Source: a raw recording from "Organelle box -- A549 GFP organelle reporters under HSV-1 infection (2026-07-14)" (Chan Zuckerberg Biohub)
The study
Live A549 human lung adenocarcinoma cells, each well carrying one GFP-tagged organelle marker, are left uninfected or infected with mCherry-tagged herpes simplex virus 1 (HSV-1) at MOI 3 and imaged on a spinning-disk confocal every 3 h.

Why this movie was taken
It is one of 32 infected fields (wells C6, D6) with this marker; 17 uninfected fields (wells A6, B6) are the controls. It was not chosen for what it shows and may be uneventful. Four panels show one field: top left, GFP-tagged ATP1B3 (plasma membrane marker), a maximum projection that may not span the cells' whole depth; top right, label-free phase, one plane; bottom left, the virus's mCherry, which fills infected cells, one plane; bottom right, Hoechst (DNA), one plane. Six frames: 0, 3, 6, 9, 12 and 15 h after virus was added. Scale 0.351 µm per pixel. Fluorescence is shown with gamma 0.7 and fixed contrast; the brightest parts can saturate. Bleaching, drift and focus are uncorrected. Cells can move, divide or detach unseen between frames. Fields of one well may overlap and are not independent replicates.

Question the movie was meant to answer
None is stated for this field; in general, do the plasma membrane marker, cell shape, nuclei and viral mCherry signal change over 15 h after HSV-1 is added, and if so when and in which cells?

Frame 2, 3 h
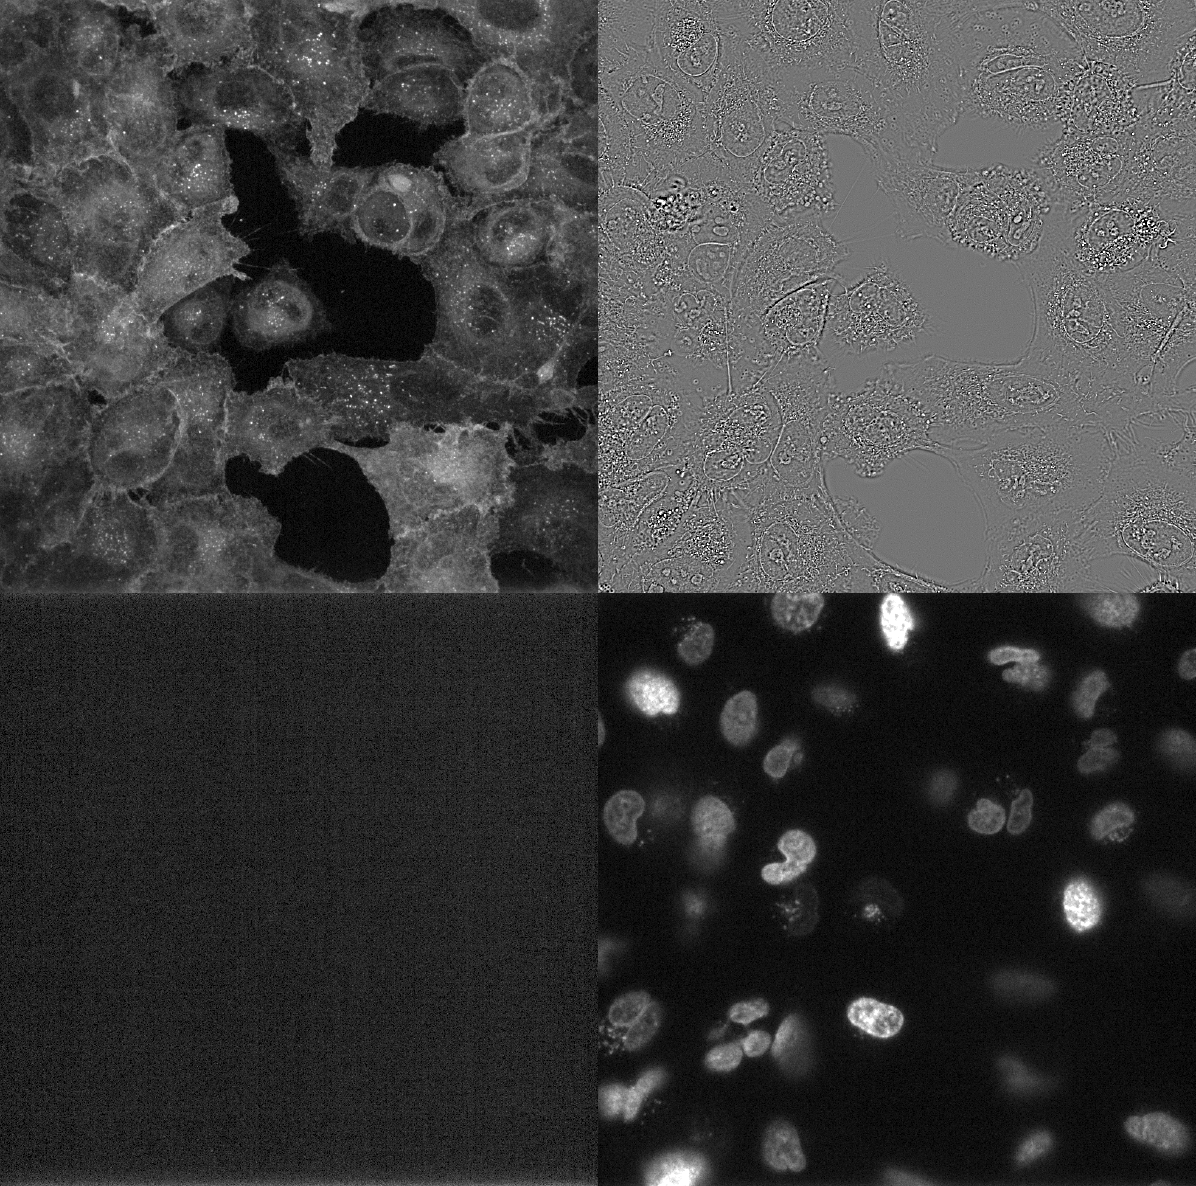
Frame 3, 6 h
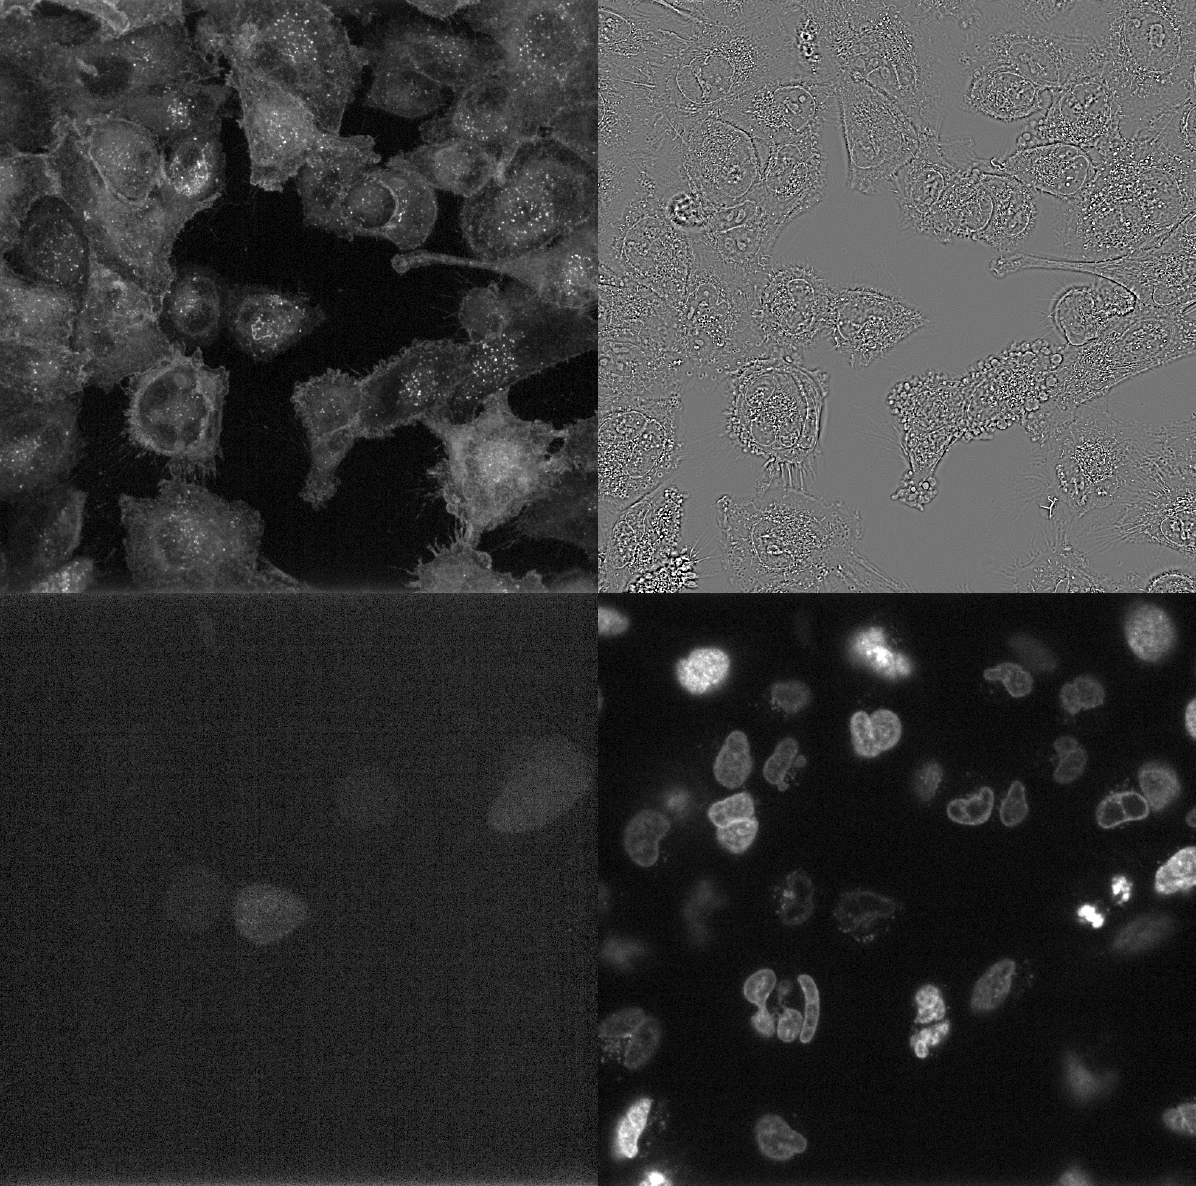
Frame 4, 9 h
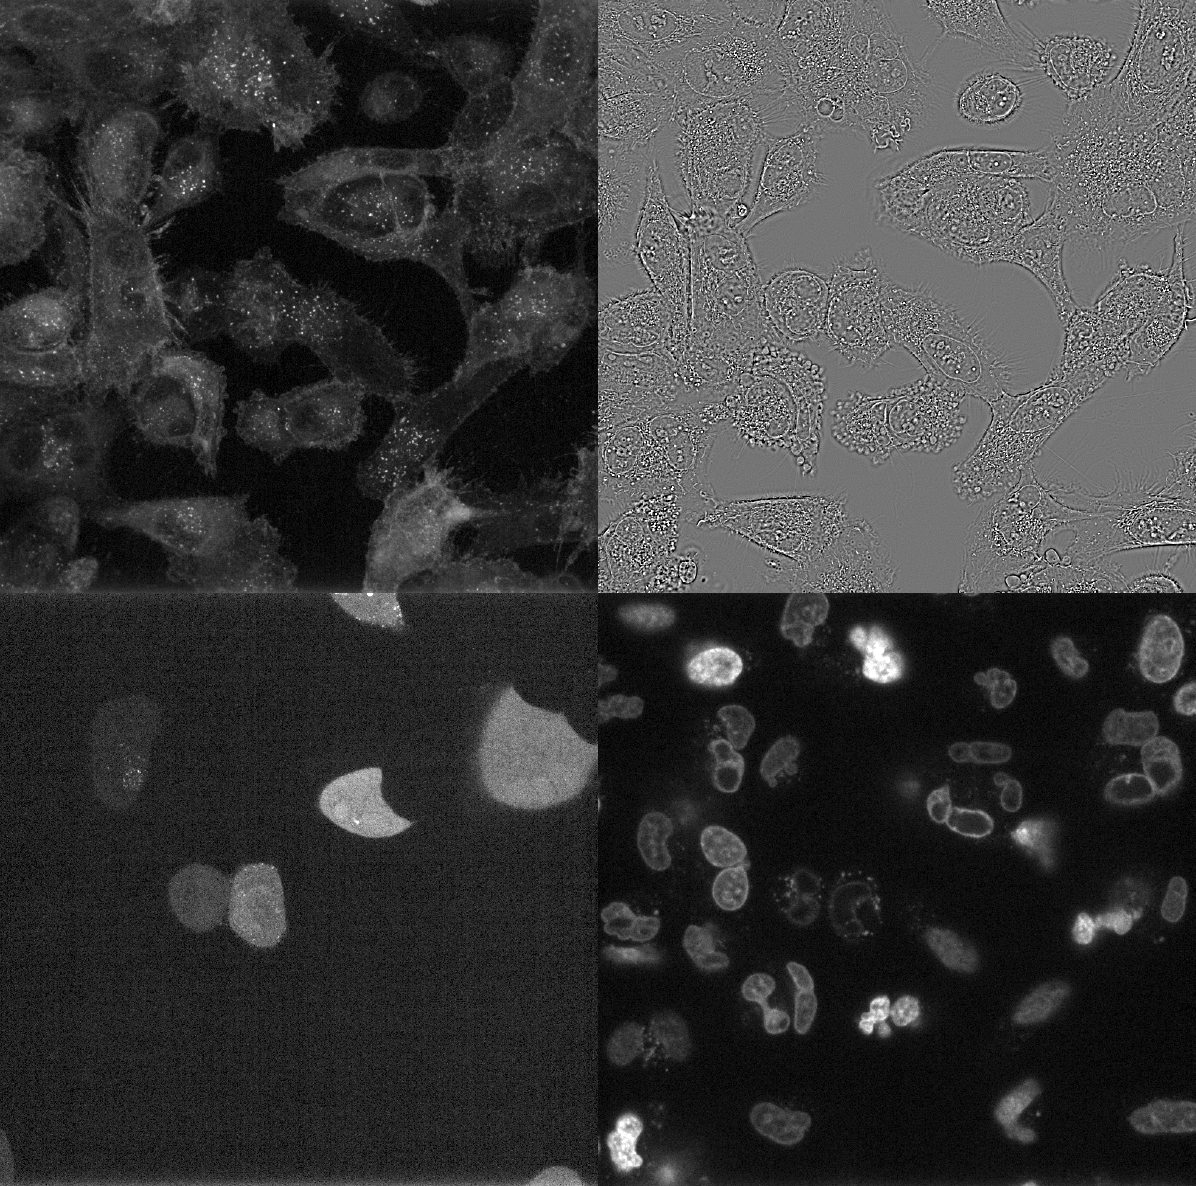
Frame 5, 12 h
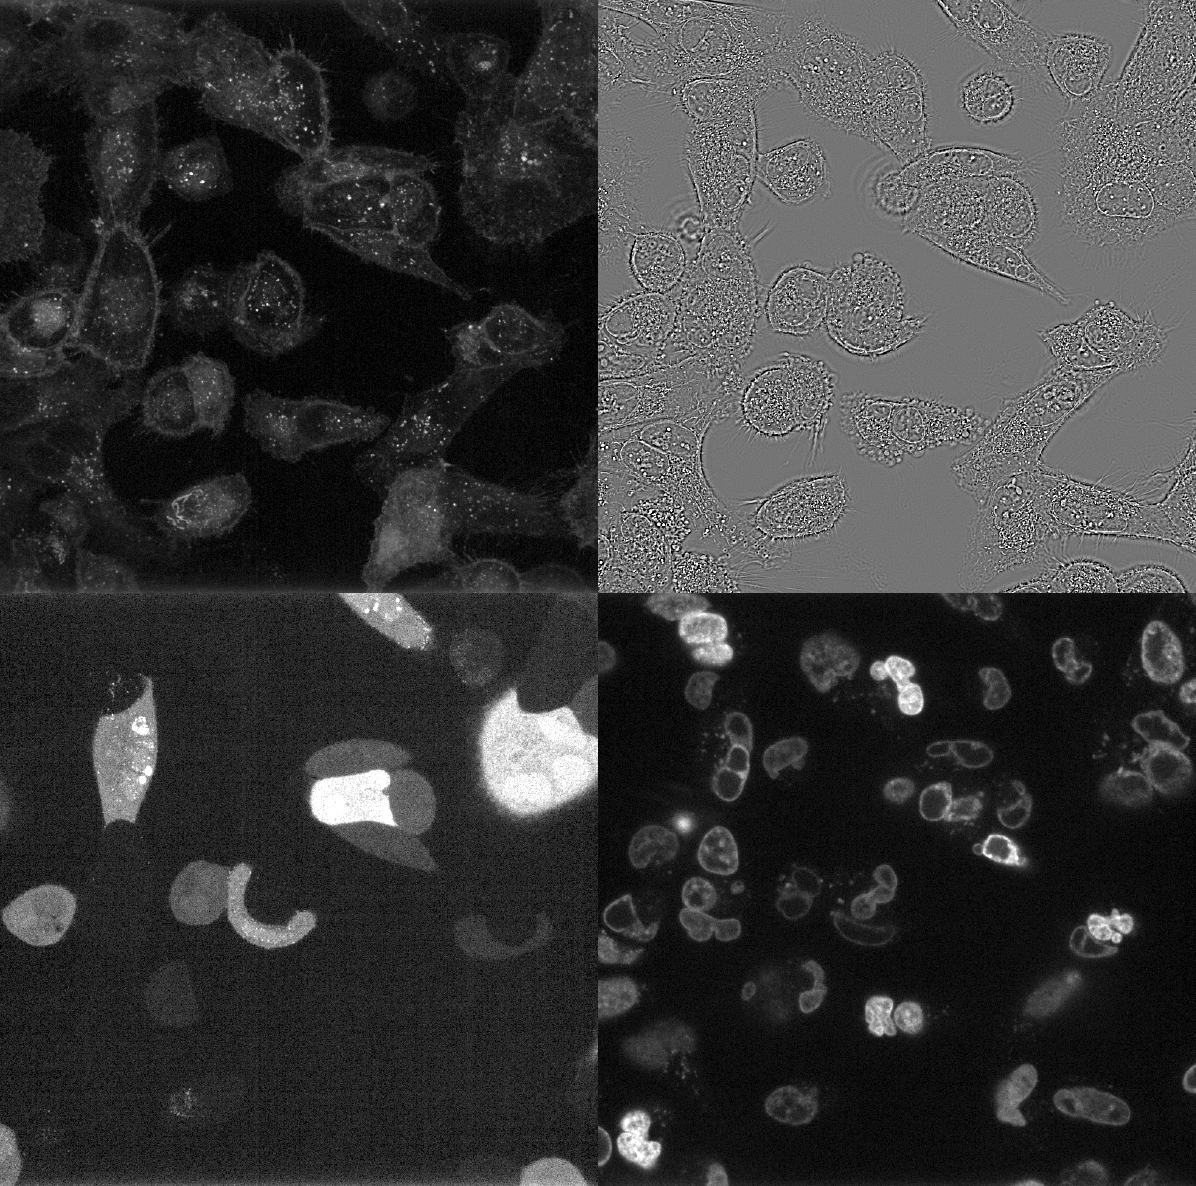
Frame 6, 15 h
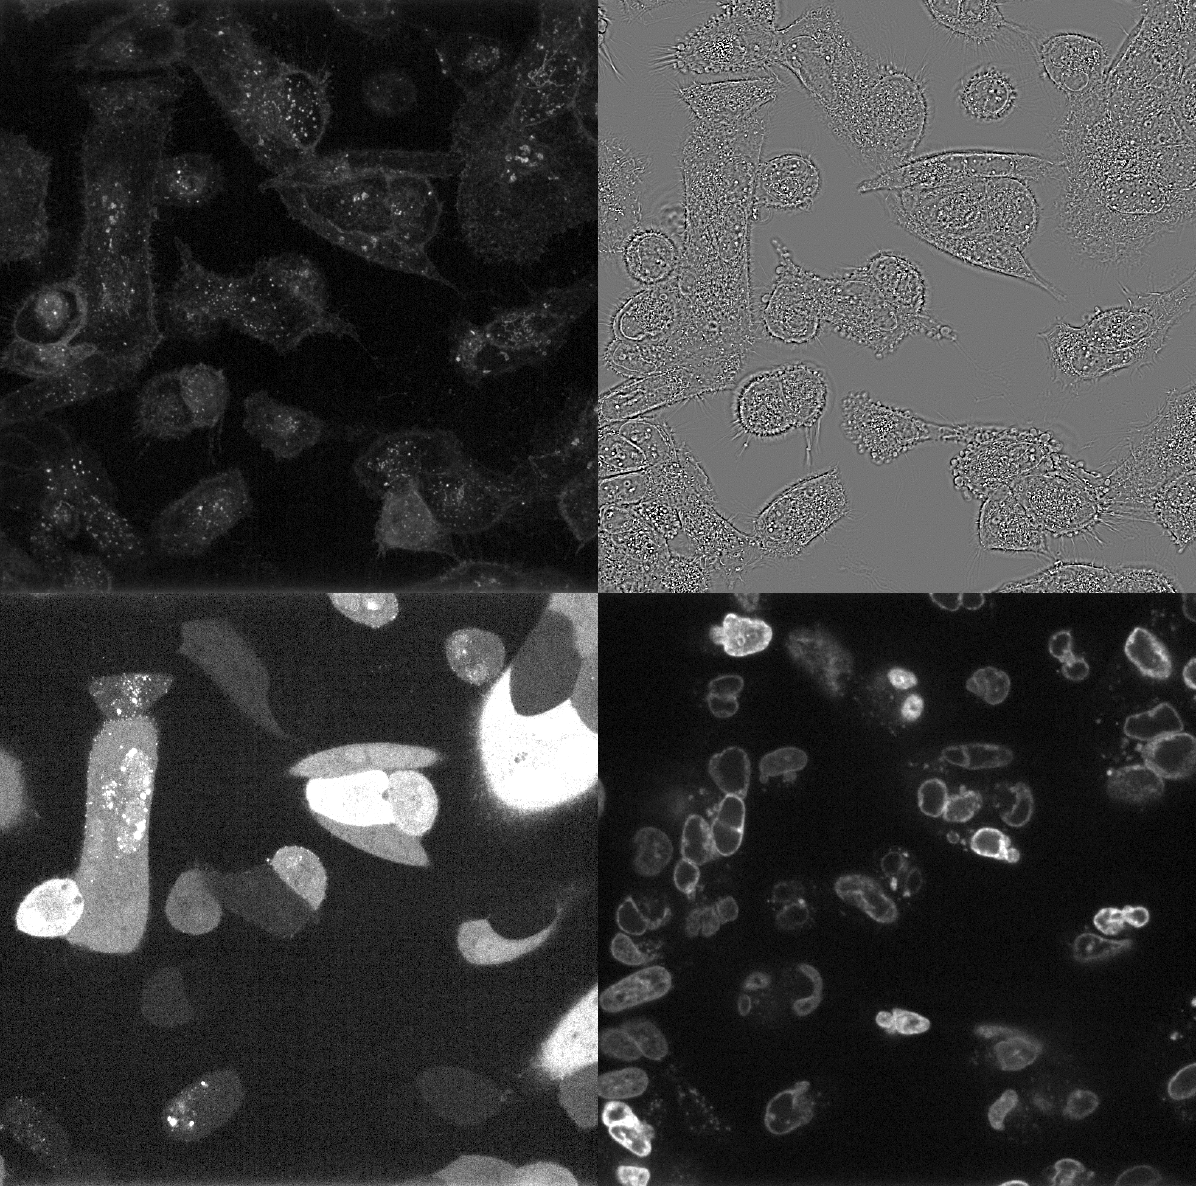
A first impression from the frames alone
Two cells become one straight, multinucleate, mCherry-filled column within 3 h: probable syncytium. Frames: at 12 h a spindle-shaped mCherry-positive cell ends sharply at a negative neighbour. At 15 h one long column holds nearly even cytoplasmic mCherry, and the ATP1B3 border between the two former cells is not visible. Nuclei toward the upper end carry bright mCherry bodies, and those lower down barely exceed the cytoplasm. Knowledge: HSV-1 glycoproteins can drive fusion, but most strains rarely form syncytia. Inference: content mixing with nuclei of different infection age is the simplest reading. Fusion appears restricted to this pair, as other touching cells keep sharp mCherry steps, so something local (glycoprotein load, a pre-existing multinucleate state, close apposition) may license it. Overgrowth or displacement of the neighbour is not excluded.

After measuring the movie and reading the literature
Infected cell probably fused with its neighbour
In one event, between 12 and 15 hours after herpes simplex virus was added, an infected cell full of red protein and the red-negative cell below it gave way to one long cell with nearly even red and about six nuclei, most simply explained by fusion, although no frame caught it and a nearby pair shows that cells can rearrange greatly in the same time.

HSV-1 makes proteins that can merge membranes, yet infected cells rarely fuse. The first reader saw a possible exception. The deciding tests, frames within the 3 h gap, a z-stack of the mCherry, two-colour labelling and blocking of fusion, cannot be run on this file, so the cause stays untested.

What is seen is one event. At 12 h a cell filled with viral mCherry meets a neighbour with almost none, 991 against 20 units, and the neighbour has a complete membrane outline. At 15 h one column covers both positions and 85% of the neighbour's earlier footprint. Its cytoplasm is even within 7% and phase shows one outline. Among 105 measured contacts in four fields, only 8 have as little as a 0.14 log step. Nuclei with bright mCherry bodies, two intermediate ones and a lobed one lie in that column, accounting by position for those of both cells. Nuclei that look differently advanced thus appear to share cytoplasm.

Several results weaken this. The vanished membrane line counts for little, because 83 of 105 other contacts also lack a strong line by an automatic measure. Total mCherry rose 2.66-fold, more than in any of 16 comparison regions, so spreading of existing protein is not enough. Either synthesis was unusually strong or the neighbour began making its own. Four of 14 formerly negative regions reached 757 or more within 3 h, one of them probably through movement. And a nearby pair, a crescent-shaped cell around a negative one, was wholly rearranged over the same 3 h, so displacement is realistic. Against displacement, about six nuclei remain in one plane and no hidden outline or displaced cell is seen. I put fusion at about 65%. Viral glycoproteins as its cause are an inference; uninfected cells cannot be scored for mixing, and some are multinucleate anyway.

No clear second case appears in three other infected fields, with one dim place unresolved. That is not evidence of restriction to this pair, since the screen cannot see fusion between equally bright or negative cells. What might have licensed this pair was not tested.

The record has no paper and names no strain. The nearest paper opened, PMC5962101, shows syncytia with drug or mutant virus in fixed cells, and a review traces them to 1951. What is left is one probable live example in A549 cells: worth re-imaging at short intervals, but a known kind of event.

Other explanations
1. Upper cell spread over, under or in place of the lower cell, about 15%. For: rearrangement of a nearby pair in the same interval; overlaps are common; mCherry and Hoechst are single planes. Against: about six nuclei remain in one plane, no second outline in phase or GFP, footprint 85% covered, no displaced cell identified.

2. The lower cell began its own mCherry and happened to match, about 13%. For: 4 of 14 regions negative 3 h before reached 757-1229, though the highest, at (279,301), lies in the rearranged pair and is probably movement; it would explain the large total rise; two lower nuclei became ring-like; the border line is often undetectable. Against: random 15 h regions match within 0.1 log units in 7.4% of pairs; nuclei of both kinds lie side by side.

3. Already joined (incomplete division or a bridge), about 5%. For: both were multinucleate and ancestry before 9 h is unresolved. Against: the 50-fold step at 12 h excludes an open connection then.

4. Artefact or other, about 2%: drift, clipping, display scaling and frame repetition do not fit. GFP's maximum projection could hide or add a border, so it is not relied on; single-plane mCherry could miss a cell above or below, which is rival 1. Medians over lanes could hide a thin border but not a step in level. Three-hour sampling could make movement look like fusion.

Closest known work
Nearest opened: PMC5962101 (passages). States that cell fusion rarely occurs in HSV-1 infections, that mutations in four viral genes cause syncytia, and that wild-type KOS and 17 form them with salubrinal; its fusion assays read at 12-18 h. Same: fusion of neighbouring HSV-1-infected cells. Differs: fixed ZO-1/DAPI images, drug or mutant virus, no live cytoplasmic mixing; A549 was not in the passages read. Left as new: at most one probable live event in A549 with a virus of unknown strain.
PMC13556964 (opened): review; HSV-1 syncytia reported since 1951, clinical isolates rarely syncytial, mutants easily isolated. No live A549 event in the passages read.
PMC13011426, PMC5977213, PMC9262197 (opened, word searches only): no report of HSV-1 syncytia found.
PMC3177890 (abstract only): syndecan-1 in HSV-1 fusion; molecular assay.
PMC10892784 (abstract only): gB of a hyperfusogenic strain.
PMC5671993 (abstract only): onset of HSV-1 gene expression varies by more than 3 h, which supports rival 2.

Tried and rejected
Phase registration failed; Hoechst was used. A first column segmentation included the bright left neighbour and gave a false 3.6-fold rise; corrected to 2.64 and 2.66 by a separate segmentation. The missing GFP line was tested against other contacts and found weak. Two regions that also doubled in area were inspected: at (299,199) in the main movie the segmentation joined a cell of 622 to one of 154; in field_C_6_14, (283,163), it joined a bright cell's edge to a dim sheet, whose own origin stays unresolved. Some of the 105 contacts may be segmentation splits within one cell. The reader's claim that fusion is confined to this pair is not established: the screen misses fusion of two negative or equally bright cells. Its proposed local licensing factor was not tested. Ancestry before 9 h is ambiguous.

